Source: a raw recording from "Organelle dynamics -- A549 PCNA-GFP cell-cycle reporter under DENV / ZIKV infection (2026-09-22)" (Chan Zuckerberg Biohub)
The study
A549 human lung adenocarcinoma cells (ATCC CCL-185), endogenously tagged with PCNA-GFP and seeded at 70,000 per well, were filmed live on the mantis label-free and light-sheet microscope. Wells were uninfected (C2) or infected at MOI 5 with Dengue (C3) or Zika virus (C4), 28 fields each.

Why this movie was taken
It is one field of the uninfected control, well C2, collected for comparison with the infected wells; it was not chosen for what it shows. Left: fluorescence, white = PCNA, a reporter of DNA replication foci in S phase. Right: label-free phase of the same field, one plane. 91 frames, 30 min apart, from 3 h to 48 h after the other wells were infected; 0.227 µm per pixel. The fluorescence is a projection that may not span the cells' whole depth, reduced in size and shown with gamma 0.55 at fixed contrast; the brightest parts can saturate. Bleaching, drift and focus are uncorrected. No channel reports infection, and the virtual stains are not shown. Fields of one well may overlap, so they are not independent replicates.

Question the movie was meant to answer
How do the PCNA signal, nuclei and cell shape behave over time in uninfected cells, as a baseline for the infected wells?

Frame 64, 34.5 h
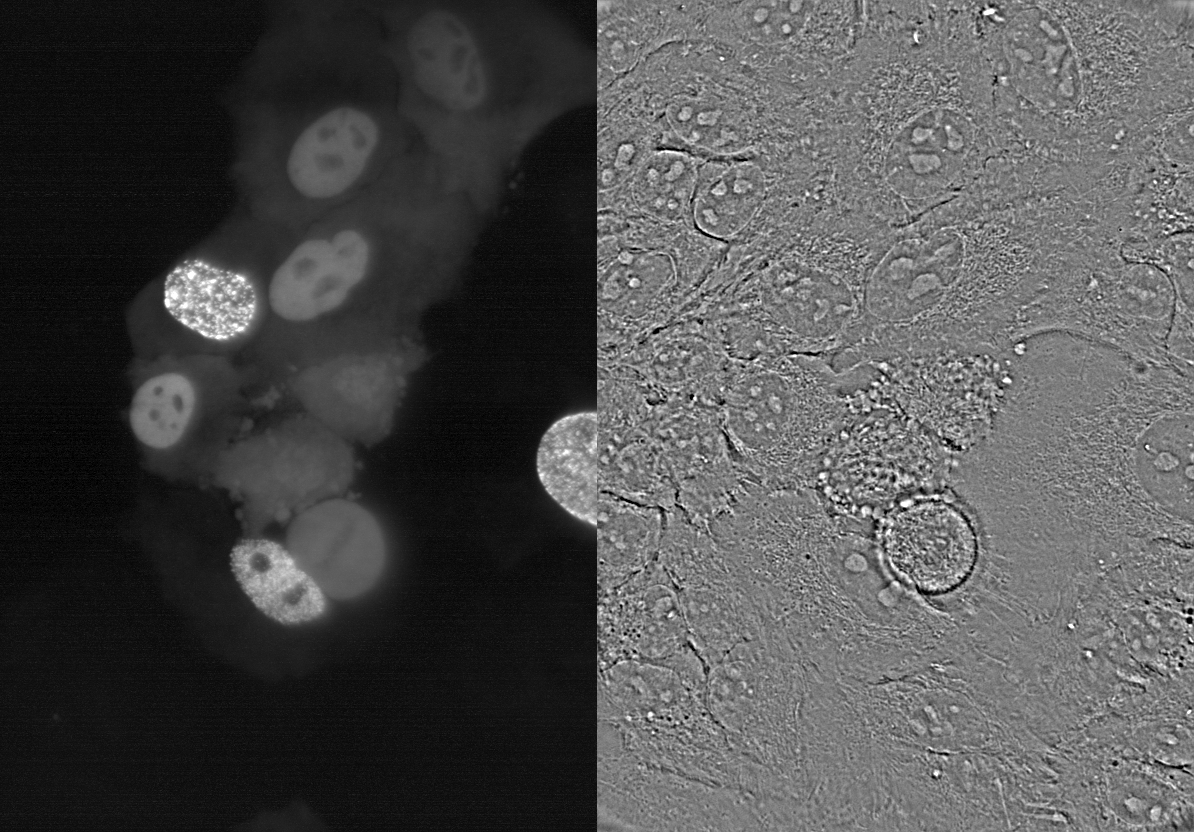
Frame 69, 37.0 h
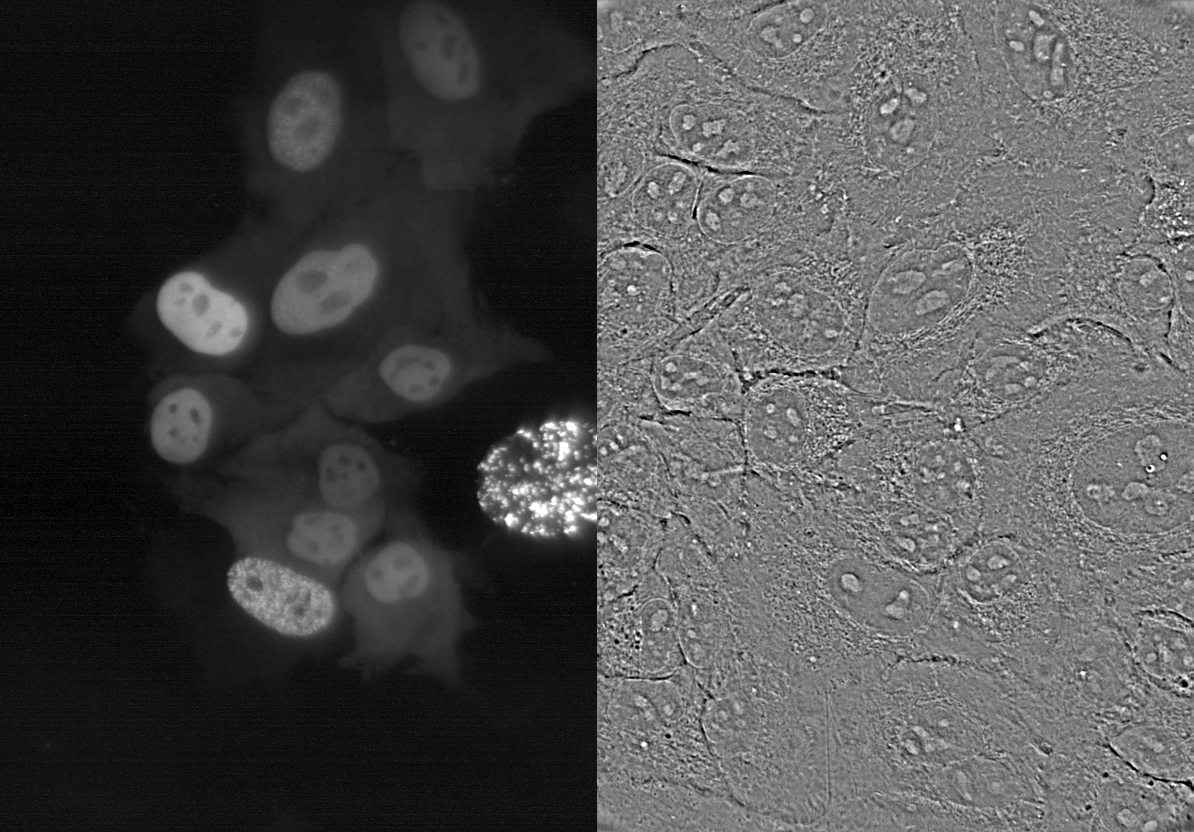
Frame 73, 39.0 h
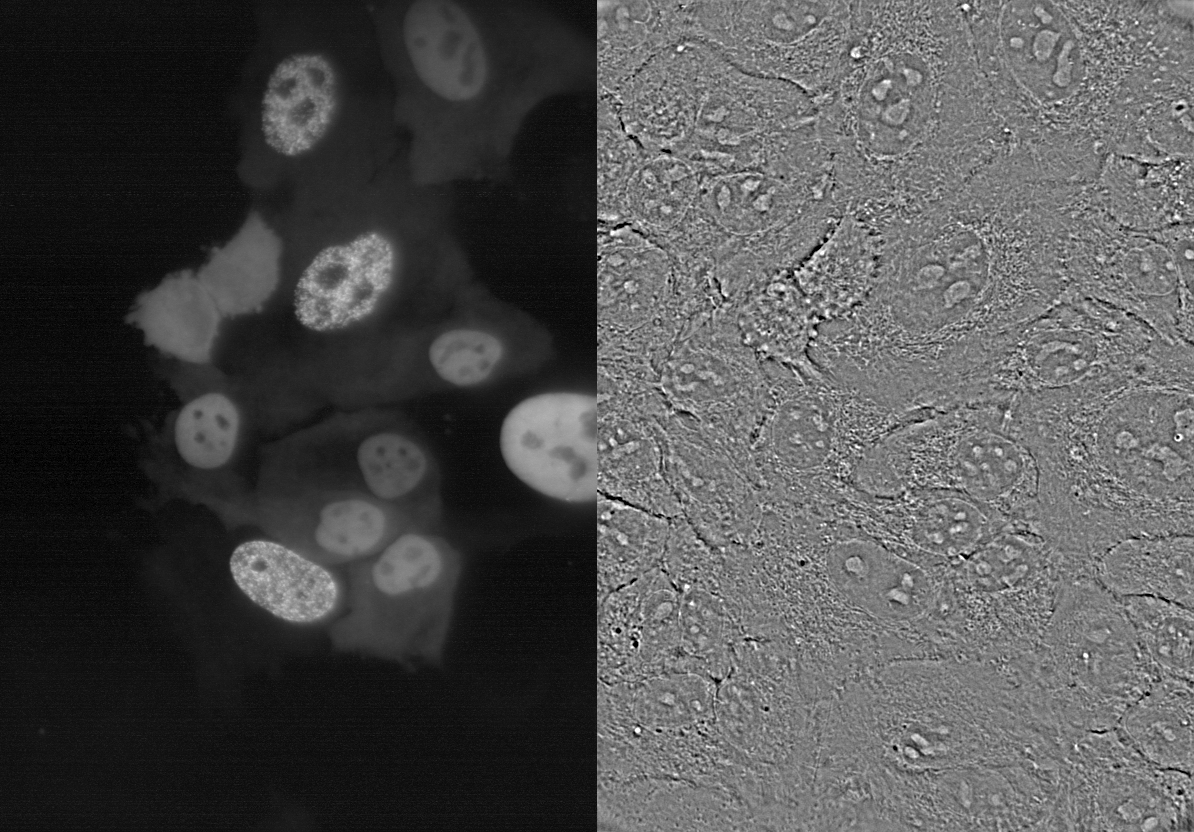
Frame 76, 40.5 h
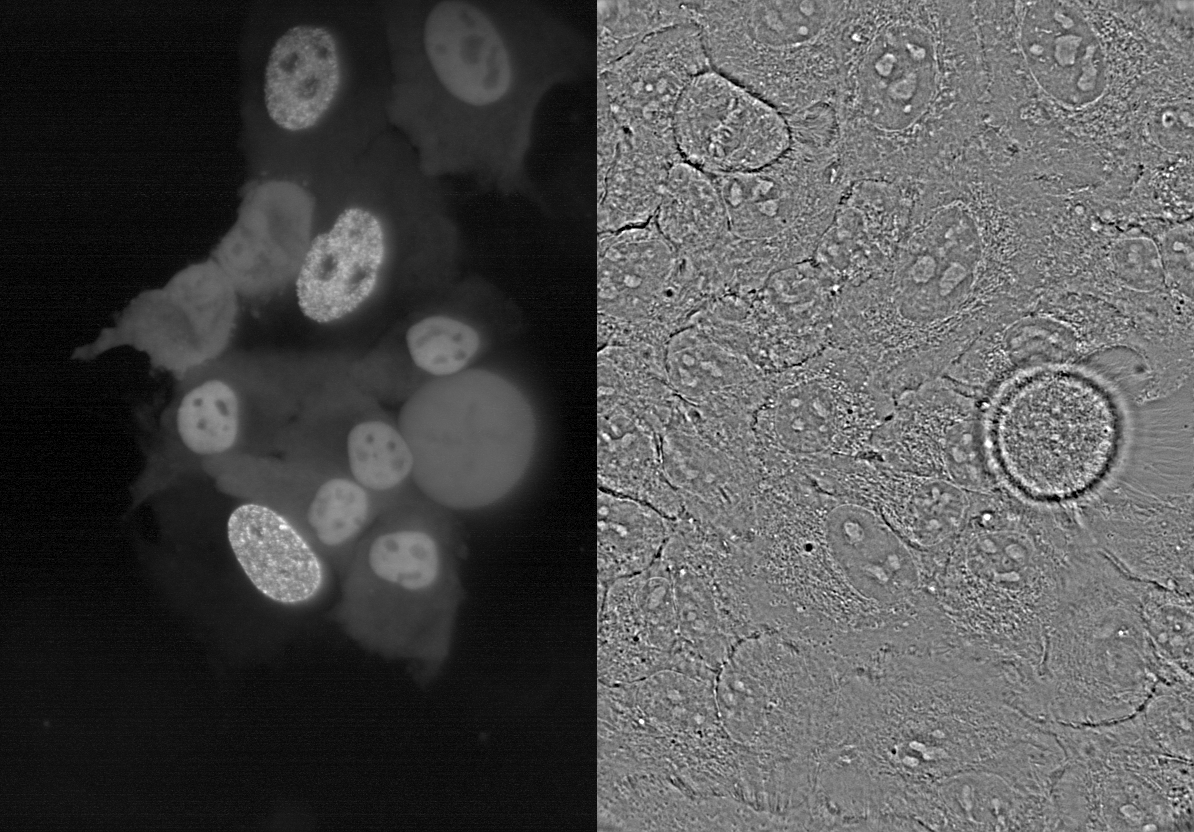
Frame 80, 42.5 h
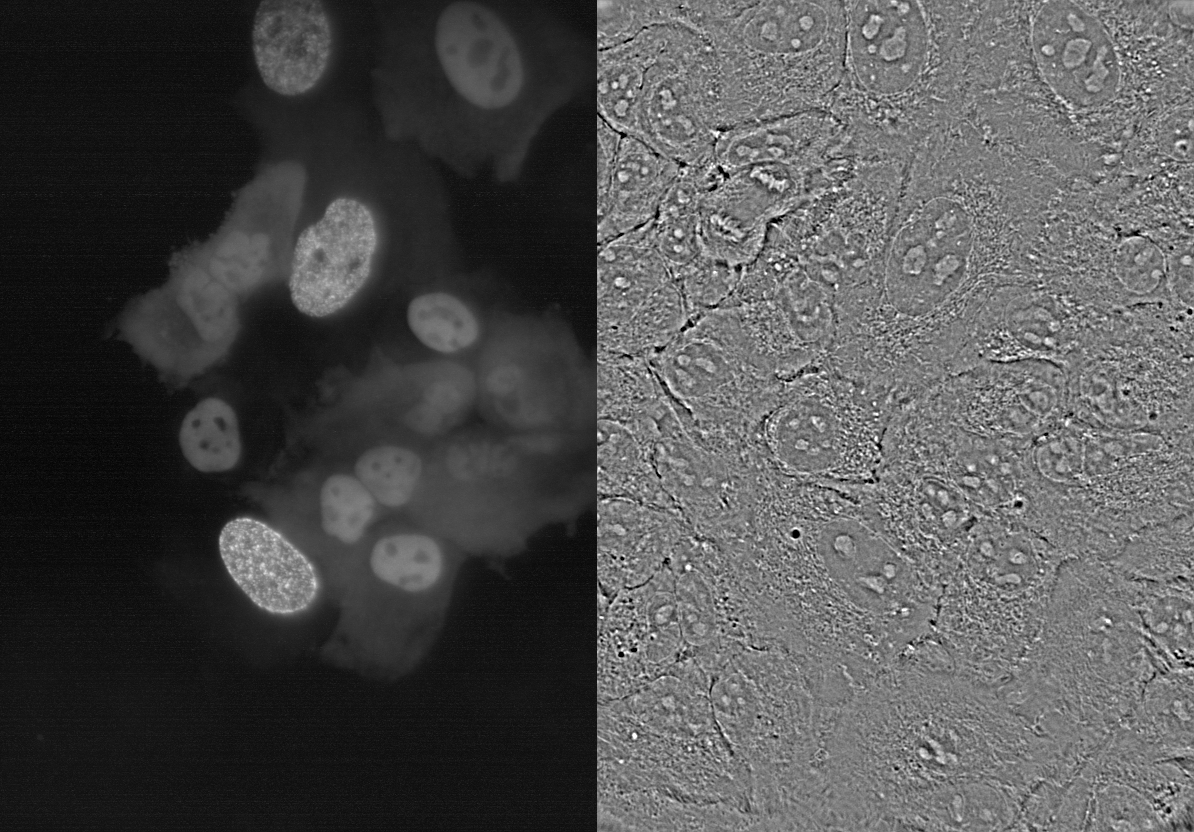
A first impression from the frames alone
G1 lengthens in cells born after about 32 h, even within one lineage. The sisters born at 10.5 h began S phase after about 6 h, and the central cell's daughters born at 30 h began after about 7 h. The four granddaughters born at 34.5-35 h show no PCNA foci by 48 h, about 13 h after birth. The visible daughter born at 32 h shows none after about 16 h. In the first lineage G1 has therefore at least doubled in one generation. The field becomes crowded over the same period, so contact inhibition is possible. Accumulated light damage, medium exhaustion or stress inherited from the mother are alternatives. This matters for a control, because a late loss of S-phase cells in infected wells could be mistaken for a viral arrest.

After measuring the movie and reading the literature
Wait before DNA copying varies, early and late
In five films of one uninfected well, 18 of 29 cells born early waited more than 13 hours to copy DNA, and 13 of 16 born late did too; this difference is small enough to be chance, so a lengthening with time is neither shown nor excluded, although daughters in two fields did wait longer than their mothers.

First, what could not be tested: no p21 or CDK2 reporter, no low-light, fresh-medium or low-density control, and per-cell density was not measured. The cause is therefore open. The statistical test of the claim did not reach significance, but it is small and points the claimed way.

A cell born at division waits in G1 until PCNA gathers into foci. The reader's timings hold: 5.5, 6.5, 7.5 and 7.5 h for four cells born at 10.5 and 30 h, and no foci in 5 of 5 cells born at 32.5-35 h, followed for 13-15.5 h. The five come from three mothers.

The reader left out slow early cells. In the same field, two sisters already separate at frame 1 waited at least 18.5 and at least 45 h. Across five movies of one well, 18 of 29 cells born before frame 59 had not entered S phase 13 h later, with such cells in every movie. Conversely, 3 of 16 late-born cells entered within 6.0, 8.5 and 10.5 h. Thus 11/29 early and 3/16 late cells entered within 13 h (p 0.16, mothers permuted; without the main movie 7/23 and 3/11, p 0.61). Birth time as a continuous variable gives p 0.39, and families with any S entry are 6/15 and 3/9.

Evidence against my reading must be stated. Following mothers to daughters, 5 of 6 decidable families lengthen, two in this field and three in another; one shortens, from at least 17 h to 6 h. So the within-lineage observation repeats. However, only fast mothers divide early enough to have daughters in the film, and average daughters would look slow beside them. I did not model how much of the effect this explains. Also, 62% waiting beyond 13 h exceeds the roughly 21% quiescent fraction reported in A549, by a different measure (PMC11876327), so this well may be slow throughout.

Projection could hide foci in one nucleus, but neighbours in the same frames show them and no frame repeats. The real excerpting problem is the 48 h end of filming, which cuts off every late wait.

The best explanation is ordinary variable G1 and spontaneous quiescence, shared by sisters (R 0.53 in RPE1, PMC5364389), with selection and censoring; about 60%. A modest slowing from crowding or imaging remains possible. What is left as new is small. The useful caution is that 13 h without S phase is common in this uninfected well. G1 survival curves over all 28 control fields would decide.

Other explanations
1) Real late slowing from crowding (about 25%). For: trend sign, 5 of 6 family comparisons, phase texture (crude packing proxy) rising 8.6 to 20.4 in main. Against: textured coverage already 96% at 10 h, yet 4 of 4 main cells born at 10.5-30 h entered S within 7.5 h; 3 late cells in covered fields were fast. Per-cell local density was not measured. 2) Cumulative light, medium exhaustion (about 10%), including slowing from the start, which would fit the 62%. No dose, medium or unlit control exists, so untested. 3) Missed foci (<3%): neighbours show foci in the same frames. 4) Mother's stress inherited: compatible and untested; granddaughter nuclei look regular, while a three-way division (frames 76-78) and lobed nuclei occur elsewhere.

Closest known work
Nearest, PMC11876327 (passages opened): A549 mRuby-PCNA with CDK2 sensor; about 21% of cells lower CDK2 activity after mitosis, p21-dependent (the legend's 14/48 is 29%, so text and count disagree); p21 loss shortens G1 by removing a prolonged G0/G1-like state. Same cell line and reporter principle, unperturbed cells. Differs: no comparison by birth time in the passages read, and the fraction is lower than the 18/29 here (different measure). PMC5364389 (passages opened): RPE1; about 21% arrest (G1 >10 h); sister G1 lengths correlate, R 0.53. PMC5464964 and PMC8703172: abstracts only. Crowding and phototoxicity searches gave no direct A549 test. Left as new: only descriptive waits in this well, and a within-lineage lengthening that selection may explain.

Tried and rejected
First segmentation returned nothing, replaced. Automatic tracks failed or strayed for several crowded nuclei (other2 U1, b1, lp2, m1, k1, k2; other3 p1, q1; other4 t2, f1; other5 h2, j1); those events were read by eye. Where the automatic and by-eye onsets differ (lp2 frame 30 vs 28) by-eye was used. Early/late cut at frame 49: 9/23 vs 5/22, p 0.21, same sign. Cells already separate at frame 1 have minimum G1 values only. Mothers, not cells, were permuted, but families are related, fields may overlap and the list is not exhaustive. The other2 lineage links of the first two bright pairs and the other4 link were rechecked; one more other2 family (mother 6.5 h, daughters born between frames 73 and 76, no S by 48 h) was too short to count.

